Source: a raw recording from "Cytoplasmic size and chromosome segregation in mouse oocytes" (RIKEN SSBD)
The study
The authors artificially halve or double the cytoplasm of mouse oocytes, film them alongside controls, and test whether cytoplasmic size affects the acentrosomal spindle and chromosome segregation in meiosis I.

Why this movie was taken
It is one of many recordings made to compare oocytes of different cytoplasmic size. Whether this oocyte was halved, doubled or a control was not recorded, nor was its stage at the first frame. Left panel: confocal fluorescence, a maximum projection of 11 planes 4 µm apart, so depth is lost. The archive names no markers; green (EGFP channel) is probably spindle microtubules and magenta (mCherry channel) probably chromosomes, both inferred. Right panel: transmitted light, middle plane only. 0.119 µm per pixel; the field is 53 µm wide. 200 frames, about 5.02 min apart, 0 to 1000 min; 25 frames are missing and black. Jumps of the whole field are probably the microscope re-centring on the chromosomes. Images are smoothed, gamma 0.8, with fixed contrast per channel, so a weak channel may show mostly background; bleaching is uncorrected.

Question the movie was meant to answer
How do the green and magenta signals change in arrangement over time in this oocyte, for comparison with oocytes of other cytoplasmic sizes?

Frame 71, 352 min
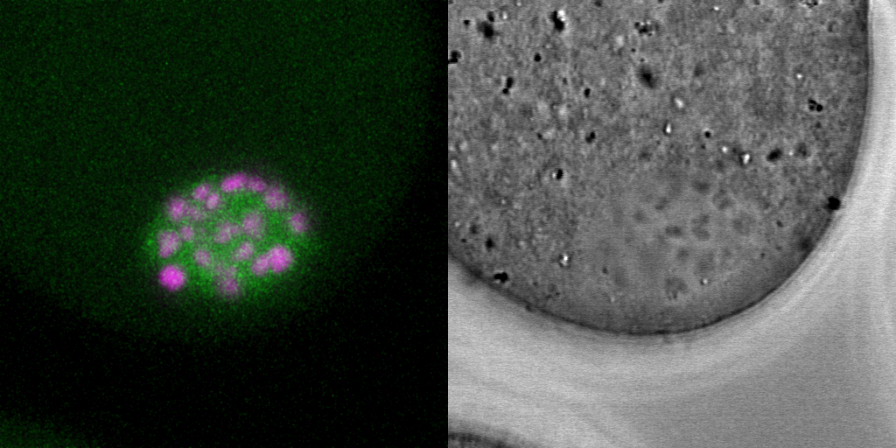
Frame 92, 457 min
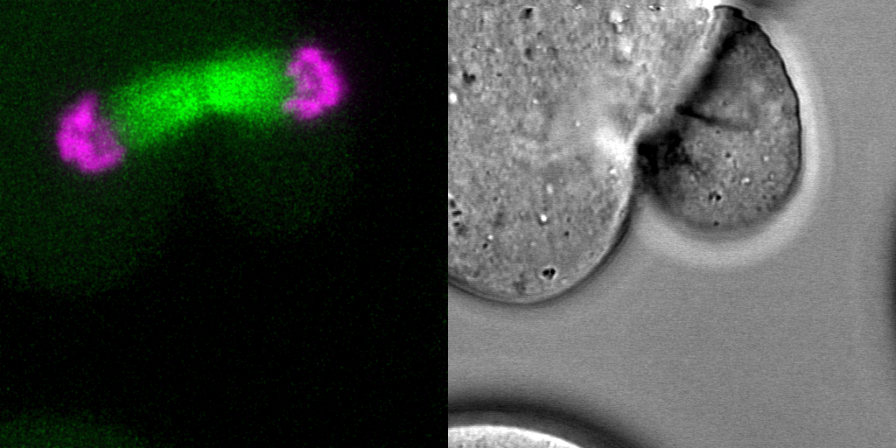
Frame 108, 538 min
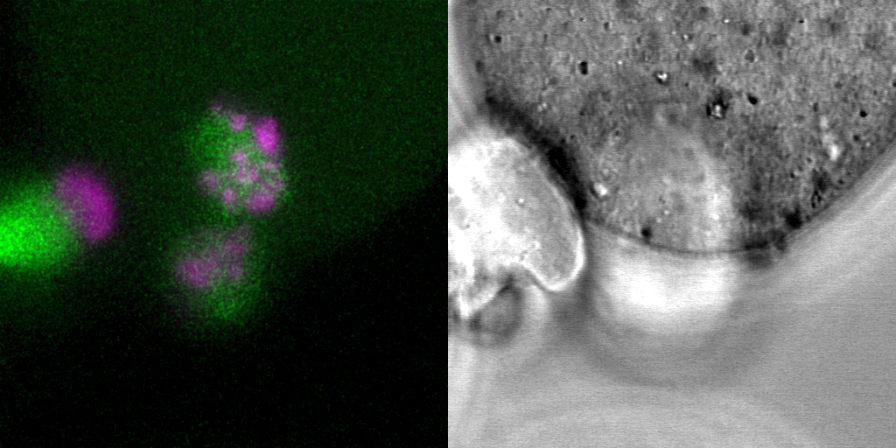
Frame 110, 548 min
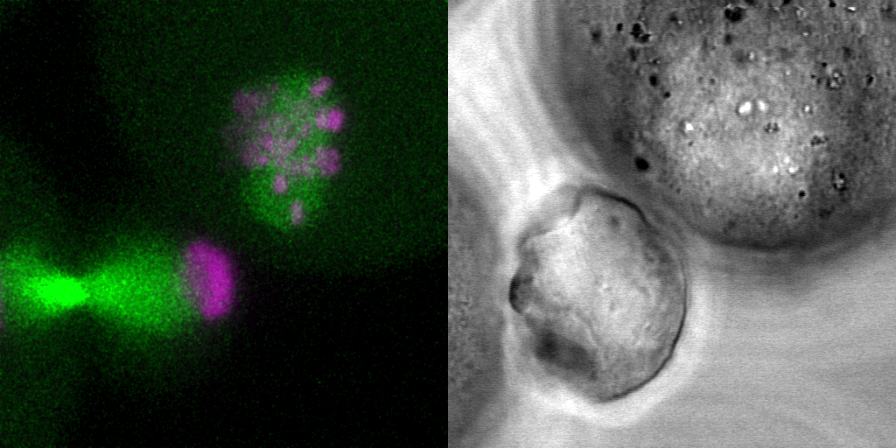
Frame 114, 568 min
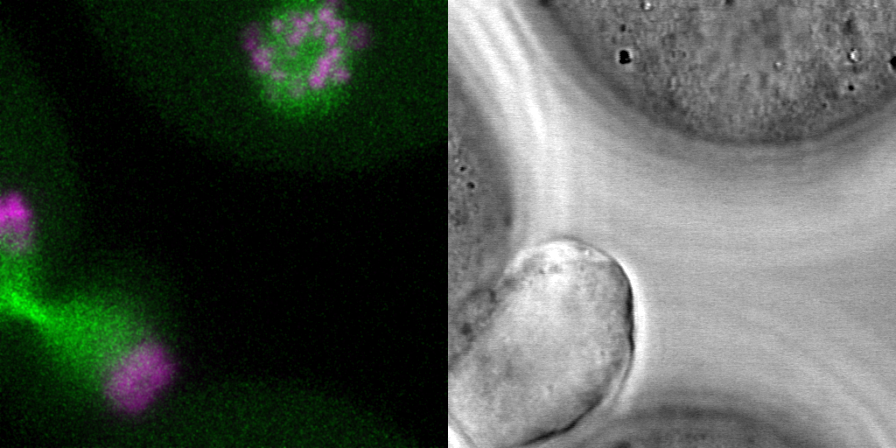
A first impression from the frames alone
A seemingly one-sided furrow bows the anaphase spindle and coincides with its redirection into a small polar body. Seen: the spindle lies nearly parallel to the cortex at 432-442 min. By 452-457 min the midzone is arched and both homologue sets angle toward the same side. At 457 min a deep cleft enters from that concave side, while the opposite side of the neck still looks broadly continuous. By 482 min the bridge is straight and one set lies in the polar body. Inference: ingression from one side may push and bend the midzone, helping turn a parallel spindle into an asymmetric division. Known from other mouse oocytes: actin can push the anaphase spindle outward. The movie cannot tell whether the furrow bends the spindle or a bent spindle directs the furrow.

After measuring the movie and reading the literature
One-sided notch as egg spindle tilts outward
In this one mouse egg a dividing spindle lying along the cell edge had a notch in the cell surface over its middle, then bowed slightly for about 10 minutes and straightened into a small polar body; the cause of the bow is untested and one-sided furrows of this kind are already known.

Said first: the tests that would show a furrow bending the spindle (blocking ingression, 3D membrane and actin imaging, sub-minute sampling) cannot be run here, and one of the three comparison movies goes against the idea.

What is seen, in one oocyte. The spindle lies nearly parallel to the cortex before and at anaphase (4-11 deg to the fitted tangent). At 442 min the transmitted-light plane shows a notch over the spindle middle between two bulges, about 5 um deep by eye. At 452-462 min the midzone lies 1.4-2.0 um off the line joining the chromosome sets, away from the near cortex, with the sign holding over 12 threshold choices; at 467 min the offset is 0.3 um and the spindle has turned so that one set ends in a small polar body.

What changes in the first account. The notch precedes the bow; it does not first appear at 457 min. The continuity of the opposite side is not shown: that shoulder is at the edge of the field, and a dark boundary crosses most of the neck in the single light plane. Projection cannot bow a straight spindle, but it can hide a far-side furrow and distort the size and sign of a bow that is partly in depth.

What counts against the causal reading. The offset at 447 min is toward the cortex. Later 'straight' frames drift to 1.2 um the other way. L26, with a perpendicular spindle and no one-sided notch seen, holds a 1.2-1.5 um bow. L8, near-parallel and with a notch, bends 6 um in the opposite sense at every threshold. L43 bows 7 um in the same sense, but its bow is already present when its bulge is first seen, so order cannot be told. Thus notch-then-bow is counted in 1 of 4 movies and the same sense of bow in 2 of 4. An automated notch depth failed and is not used.

The best description is a known one. In mouse meiosis I, non-perpendicular spindles furrow the near cortex only, and protrusion can rescue asymmetry (PMC6168559). In meiosis II, one-sided furrowing with rotation (PMC3179692), and a tested balance of inward furrow and outward chromosome forces on a slightly bending spindle (PMC8448345), are published. What is left is one meiosis I example with a small measured bow and an early notch. Whether the middle is pushed, the ends are drawn out, or the spindle folds as the polar body is squeezed out stays open. The source paper's full text was not reachable; its abstract does not mention this.

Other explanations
1. Ends drawn outward, rather than middle pushed (about 30% as main cause of the bow): two bulges flank the notch at f89, and the meiosis II model has both forces, so not exclusive. Untested.
2. Folding or buckling of an elongating spindle as the polar body is squeezed out and settles (about 30%): L18 elongates 18 to 30 um over f89-94, and L8 bends as its polar body rolls over. Against in L18: straightest when longest.
3. Projection: a straight rod stays straight in projection, so it cannot create the bow (under 5%). It can, however, turn an out-of-plane curve into an apparent reversal, alter its size, and hide a furrow on the far side, so it could produce the apparent one-sidedness.

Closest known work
Nearest: PMC6168559 (opened), mouse meiosis I. Spindles not perpendicular to the cortex furrow about 10 min earlier, at the nearby but not the distal cortex (n=11; mean midzone-cortex distance 7.1 um at anaphase onset); if one pole becomes anchored, furrowing is delayed and protrusion gives asymmetric division (n=13, Fig. 8f, by caption). Same stage, one-sidedness and outcome. Differs: no midzone curvature in the passages read; its asymmetric cases delay the furrow, while here a notch is already present at 442 min.
PMC3179692 (opened): meiosis II; unilateral furrow over the midzone plus cap protrusion rotates the spindle, then bilateral furrowing. Same sequence, different division.
PMC8448345 (opened): meiosis II; RhoA-dependent ingression moves the midpoint inward while both DNA clusters are attracted outward; a PLK1 inhibitor blocks ingression and rotation; the model lets the spindle 'slightly bend, as observed in experiments'. The proposed mechanism, tested, in meiosis II.
PMC7341875 (opened): meiosis I; unilateral furrowing nearer the midzone in Nampt- or Mos-depleted oocytes without clear protrusion.
Left as new: one meiosis I example with a measured small transient bow and an early notch that still ends in a small polar body.

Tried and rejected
Green-background silhouette as a two-sided furrow gauge: far side often outside the field and projection fills clefts. Automatic light-plane outline: tracking errors at f87 and f89, rejected. Plate-axis angles: too noisy. First midzone tracer: contaminated, replaced by a local ridge with threshold sweep, extended to L8. Midzone values in dim early frames (L18 f89-90, L26 f85, L8 f84-85) are less reliable. The L43 f101 circle fit failed and is ignored. Fitted radii (29-31 um for L18, L26, L43; 36-42 um, unstable, for L8) come from partial arcs and are not used to assign treatment.

